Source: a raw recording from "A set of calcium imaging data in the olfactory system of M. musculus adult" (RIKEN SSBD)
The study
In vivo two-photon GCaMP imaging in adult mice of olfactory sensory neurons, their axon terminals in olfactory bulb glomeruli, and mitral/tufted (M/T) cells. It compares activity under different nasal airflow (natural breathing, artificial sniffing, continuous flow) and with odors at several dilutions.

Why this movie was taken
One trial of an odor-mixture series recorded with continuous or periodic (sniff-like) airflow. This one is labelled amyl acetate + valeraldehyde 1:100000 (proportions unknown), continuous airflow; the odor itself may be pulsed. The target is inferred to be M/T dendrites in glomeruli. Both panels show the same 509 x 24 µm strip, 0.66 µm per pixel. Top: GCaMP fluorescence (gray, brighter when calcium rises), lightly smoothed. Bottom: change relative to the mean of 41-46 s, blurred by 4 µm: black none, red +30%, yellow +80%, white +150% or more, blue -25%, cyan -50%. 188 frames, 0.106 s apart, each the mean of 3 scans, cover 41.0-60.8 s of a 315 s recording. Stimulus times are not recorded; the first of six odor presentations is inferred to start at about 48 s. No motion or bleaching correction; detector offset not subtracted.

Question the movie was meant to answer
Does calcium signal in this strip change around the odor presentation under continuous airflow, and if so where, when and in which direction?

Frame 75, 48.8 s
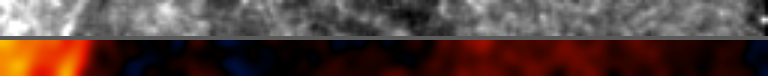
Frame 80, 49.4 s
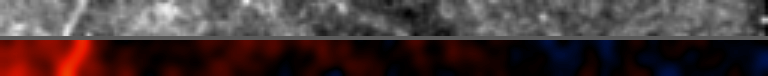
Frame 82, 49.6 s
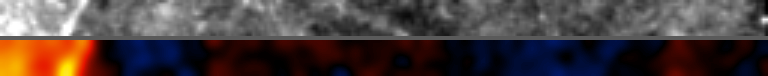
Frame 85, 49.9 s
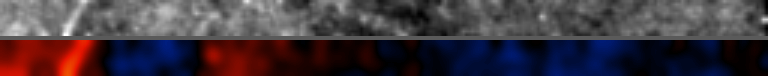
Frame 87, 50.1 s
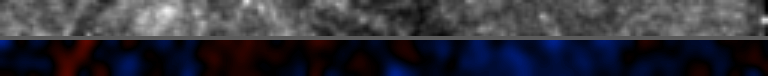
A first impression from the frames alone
An odor-timed double burst about 0.6 s apart persists under continuous airflow and then stops. Seen in frames: the M/T tufts leave baseline at 48.7 s, peak about 70% up at 49.0-49.1 s, fall to about 18% at 49.4 s, regain about 50% at 49.6-49.7 s and are back at baseline by 50.1 s, with no third burst. Per the notes, both companion trials show the same pair at the spacing of their artificial sniffs. Inference: without sniff-like airflow, the repeat must come from pulsed odor delivery, leftover nasal rhythm, or a circuit mechanism such as tufted-cell bursting cut by periglomerular inhibition. A circuit-set interval close to sniff spacing would be the notable possibility. The other territories follow no matching rhythm at this moment: the far domain is near or below its mean during the second peak.

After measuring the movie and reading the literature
Two smell bursts, probably two odor puffs
In one recording under steady nasal airflow, one smell-processing cluster in a mouse's brain lit up twice about 0.65 seconds apart and then stopped, nearly as it did in two recordings with artificial sniffs; the odor probably came in two puffs, but its delivery was not recorded.

What cannot be tested comes first: there is no odor-valve or airflow trace, one continuous-airflow movie and one presentation. The cause of the doublet is therefore inferred.

Glomeruli collect sensory axons and pass their signal to mitral and tufted cells, whose activity normally follows each sniff. A repeated burst under continuous airflow raises the idea that the bulb makes its own sniff-like rhythm.

The doublet is seen. In the territory at the left edge, calcium rises to about +68%, falls to +16%, regains +50% and is at baseline by 50.1 s, with peaks 0.647+-0.013 s apart. Nothing comparable occurs elsewhere in that trace. It is far above noise; movement, repeated frames and the averaging of three scans cannot explain it. The same territory shows a doublet in 2 of 2 periodic-airflow movies, gaps 0.611 and 0.617 s.

The airflow label is supported. The sniff rhythm of the periodic movies (0.08 left, 0.18 far) is 0.0025 and 0.007 here. During the doublet the flow-sensitive far domain has a two-cycle amplitude of 0.031, ordinary for that trace, while the periodic movies never fall below 0.134. Two flow pulses of usual size are thus unlikely; the far domain shows only one small bump, about +9%.

The simplest remaining cause is two puffs of odor in steady flow, about 70%. The interval and shape nearly match the sniff-driven doublets (r about 0.96), and the left territory has no spontaneous echo near 0.6 s.

Several measurements do not help this reading. The gap is about 30-36 ms longer and the bursts wider than under sniffing, within about 1.5 combined errors. Two weak bumps at the right edge match in this movie, but 0 of 2 periodic movies show them once the sniff rhythm is subtracted. The neighbouring m2 territory, suppressed during both periodic doublets, is not suppressed here. And the shared sniff phase of the periodic doublets is expected from inhalation alone, so it says nothing about the valve.

A circuit origin keeps about 17%. Tufted cells burst intrinsically at theta rates (Hayar 2004, cited in PMC13116878), and mitral and tufted cells can respond in several phases to one inhalation (PMC6597857).

The nearest opened work is PMC9145232: mitral and tufted cells follow odor pulsed at 2 Hz and above. What is left as new is one calcium example under labelled continuous airflow. The presumed source, Iwata et al. 2017, could not be read; the record says the odor may be pulsed. A valve record, or the other five presentations, would settle it.

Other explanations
A. Circuit-generated second burst from one odor step of about 1.2 s (tufted bursting cut by periglomerular inhibition): about 17%. For: continuous label; gap within the published theta-bursting range; slightly longer gap and wider bursts; doublet strong in only one territory. Against: the match to sniff interval would be coincidence; no spontaneous echo near 0.6 s, though absence of spontaneous echo does not rule out an odor-triggered one.
B. Leftover or transient nasal flow rhythm sampling a steady odor: about 8%. Against: far domain shows no two-cycle signal of the size flow pulses give. A small residual flow change is not excluded.
C. ON plus OFF response to a single pulse about 0.6 s long: about 4%. Against: two bursts also under periodic airflow, where one sniff-length pulse should give one.
D. Motion, splicing, averaging or display artefact: about 1%.

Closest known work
Nearest opened: PMC9145232 (passages; Dasgupta 2022): M/T membrane potential couples to odor pulsed at 2-20 Hz (29 of 70 cell-odor pairs at 2 Hz); GABA-A clamping changes coupling. Same: M/T activity following odor pulses at about this rate. Differs: electrophysiology, natural breathing, known valve times. Left as new: at most one example in glomerular calcium under labelled continuous airflow.
PMC8127944 (passages): M/T glomerular calcium follows odor plume fluctuations in awake mice; natural plumes, natural sniffing.
PMC6597857 (passages): M/T calcium responses to single artificial inhalations, some multiphasic; nearest support for the circuit rival.
PMC7378796 (passages): sniff-locking; GCaMP6f rise about 50 ms, decay about 150 ms.
PMC13116878 (passages): cites Iwata 2017, and Hayar 2004 for intrinsic theta bursting of external tufted cells (originals not opened).
PMC8664379 (passages): tufted/periglomerular inhibition in slices; no 0.6 s two-burst odor response in passages read.
PMC3027679 (passages): simulated nasal flow in rat; no matching doublet in passages read.

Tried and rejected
Gray-panel dF/F (+165%, +125%): not used because of display offset and clipping. Equal sniff phase in the two periodic movies as evidence for a sniff-locked valve: withdrawn, since inhalation alone would give it. Right-edge bumps as evidence of common odor input: downgraded, absent in 2 of 2 periodic movies after sniff subtraction. Sniff-period rhythm outside the doublet in main: not significant in 6 of 7 regions; the left process has p=0.039 at 0.4% amplitude, not significant for seven tests. Best-fitting periods near 1 s in left, far and dark explain 9-15% of variance; not taken as rhythm. A true gap difference between airflow modes: fits say +30-36 ms in the left territory, half-rise gaps disagree in sign between left (0.72 s) and process (0.60 s) against 0.63-0.66 s. m3 bumps at 49.8 and 50.7 s do not match, and similar ones recur near 59 s.

